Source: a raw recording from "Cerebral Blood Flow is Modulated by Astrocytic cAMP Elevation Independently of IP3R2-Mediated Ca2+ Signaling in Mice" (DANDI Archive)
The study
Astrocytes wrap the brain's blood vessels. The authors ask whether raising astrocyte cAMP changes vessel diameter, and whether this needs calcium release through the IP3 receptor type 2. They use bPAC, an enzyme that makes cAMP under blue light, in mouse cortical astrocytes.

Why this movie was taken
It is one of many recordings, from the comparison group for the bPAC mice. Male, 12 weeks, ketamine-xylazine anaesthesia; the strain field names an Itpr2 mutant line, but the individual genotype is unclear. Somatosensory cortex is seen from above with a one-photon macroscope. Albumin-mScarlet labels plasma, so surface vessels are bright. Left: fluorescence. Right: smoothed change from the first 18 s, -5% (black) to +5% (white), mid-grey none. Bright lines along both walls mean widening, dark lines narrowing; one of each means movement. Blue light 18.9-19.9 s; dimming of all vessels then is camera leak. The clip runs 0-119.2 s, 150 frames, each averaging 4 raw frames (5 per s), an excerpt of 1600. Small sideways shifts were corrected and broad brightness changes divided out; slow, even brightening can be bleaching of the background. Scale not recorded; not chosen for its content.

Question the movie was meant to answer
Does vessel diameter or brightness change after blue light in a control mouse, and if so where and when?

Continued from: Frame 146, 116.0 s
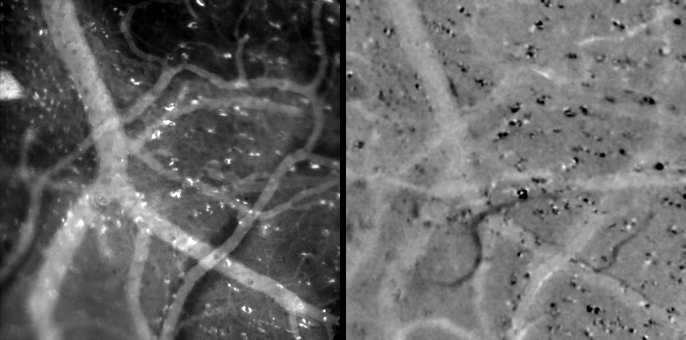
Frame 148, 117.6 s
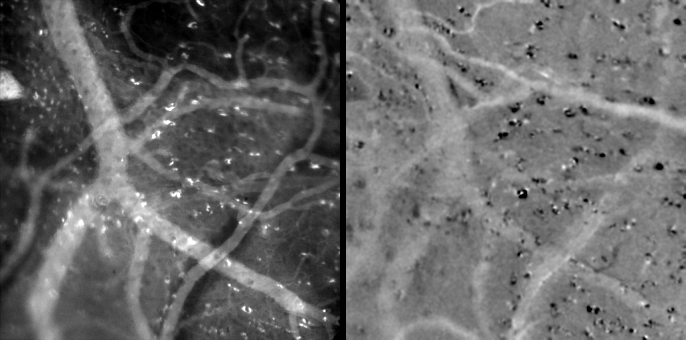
The blurred branching vessel refills strongly with plasma through several arms at once. Its arms and stem brighten weakly at 116.8 s and intensely by 117.6 s, when a fine looping twig also stands out. Arms and stem change together here, so this episode adds no evidence of direction. If the network converges, as earlier sequences suggested, its arms probably share an upstream source.

The winding vessel flushes its red-cell-rich column toward the junction. By 116.8 s its far end has recovered while the bend-to-junction stretch is dark and a tapering stream enters the junction; by 117.6 s it is near baseline. The through vessel and shared limb also lose much of their extra plasma, leaving a thin bright line along one side that probably belongs to a pial branch beneath. The finer tributary's red-cell-rich segment has largely cleared near the limb.

The arterioles continue to widen slightly, to nearly 2% above baseline on average, although the lower-right one's bright edge is mainly one-sided. The trunk shows no paired bright lines and does not widen. About 98 s after the light, blood composition is still changing within a second, and the arterioles are still swinging by amounts seen before and long after the pulse.

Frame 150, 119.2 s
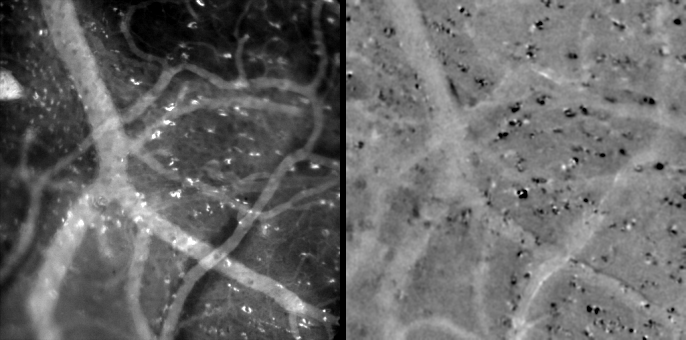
The blurred branching vessel washes out its plasma-rich blood, arms first and stem last. At 117.6 s its arms, looping twig and stem are all strongly bright; by 118.4 s the arms and twig are close to baseline while the stem stays bright, most strongly farthest from the arms, and by 119.2 s only faint brightness remains. The filling seen just before gave no direction, but this ordered clearing again fits a converging venule.

The other fine vessels are quieter: the winding vessel stays near baseline.

The arterioles end in a wide phase, with all measured stretches above baseline by about 0.5-2.5%, and more at the upper one's bend, where displacement adds. The lower-right arteriole's bright edge is mainly one-sided, but the upper one widens too, so relaxation is likelier than displacement alone. The trunk stays about 1% brighter across its lumen, with dark marks along one side and no widening. The clip thus ends about 99 s after the light with continuing blood exchange and arteriolar fluctuations of about the same size as those before illumination. No light-triggered calibre change stands out from them, although small or slow changes cannot be excluded.

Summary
Muscular arterioles deliver blood across the cortical surface, veins drain it, and finer vessels carry changing mixtures of labelled plasma and red cells that exclude the label. Before the light, the thin vessels already flickered, and the arterioles widened by about 1% near 10 s and narrowed by 1-3% at 16.8 s. The blue light dimmed the trunk and its branches at 19.2 s, and they recovered by 20.8 s, as expected of camera leak. Afterwards the arterioles kept swinging by about 1-2%, widest near 37, 51, 83 and 118 s and narrowest near 41, 65, 98 and 112 s, together at separate stretches but without the trunk, which points to drifting muscle tone. The winding vessel repeatedly passed red-cell-rich columns toward a junction (for example 4.8-5.6, 36.8-40.0 and 80.0-83.2 s), where its stream joined the through vessel's. The blurred branching vessel often filled or cleared arms before stem (77.6-78.4 and 117.6-119.2 s), as expected of a converging venule. From about 25 s the trunk's lumen brightened slowly, by about 1% at the end, with dark marks along its edges and an apparent narrowing of 1-2%; bleaching or refocusing may explain these.

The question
This movie answers it partly. No light-triggered diameter change stood out: at 20.8 and 22.4 s arterioles and trunk averaged within about 1% of baseline, and apart from one bend affected by displacement, arterioles averaged within about 0.4% of it over each later period (20-30, 30-50, 50-80 and 80-119 s). The swings began before illumination. The same measurement found 2-3% widening in two vessels of one bPAC recording, from about 7 to 26 s after light, so a change that size should have been seen; a smaller or delayed one cannot be excluded. The trunk's slight narrowing was gradual, with no step at the light. Brightness did change. The dip at 19.2 s was probably leak, whereas thin-vessel flicker began before illumination (0.0-16.8 s) and continued to the end without a rhythm common to all. The slow brightening has no clear link to the light. Repeated trials and no-light recordings are needed; one animal of unclear genotype cannot test the IP3 receptor.

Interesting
1. The winding vessel's blood separates into plasma-rich and red-cell-rich segments, its stream stays beside the through vessel's after merging (40.0 s), and the two vessels change in opposite directions before and after the light (correlation about -0.5). This could mean that they divide one red-cell supply upstream, by the uneven sharing known at dividing branches (PMC6941945). I am confident about segments, direction and opposition, less about cause. Faster imaging with labelled red cells over a wider field would find the branch point, and an awake comparison would test anaesthesia.

2. The thin flickering vessels cut across the pial pattern, are nearly invisible in raw fluorescence, and one is blurred. They may be dural, so without astrocyte endfeet, and might need excluding from the analysis; in awake mice most dural vessels constrict during locomotion while pial ones dilate (PMC4181491). Moderately sure; a two-photon depth stack with collagen second-harmonic signal would locate them.

3. Arteriole stretches far apart widened and narrowed together, roughly every 10-15 s, while the trunk did not. This resembles spontaneous vasomotion near 0.1 Hz, seen in arterioles but not venules of anaesthetised mice (PMC10942987). Fairly confident that it is arteriolar, less about a regular rhythm in so short a clip; diameter spectra from the full recording would test it, and light responses should be averaged over enough trials to cancel it.

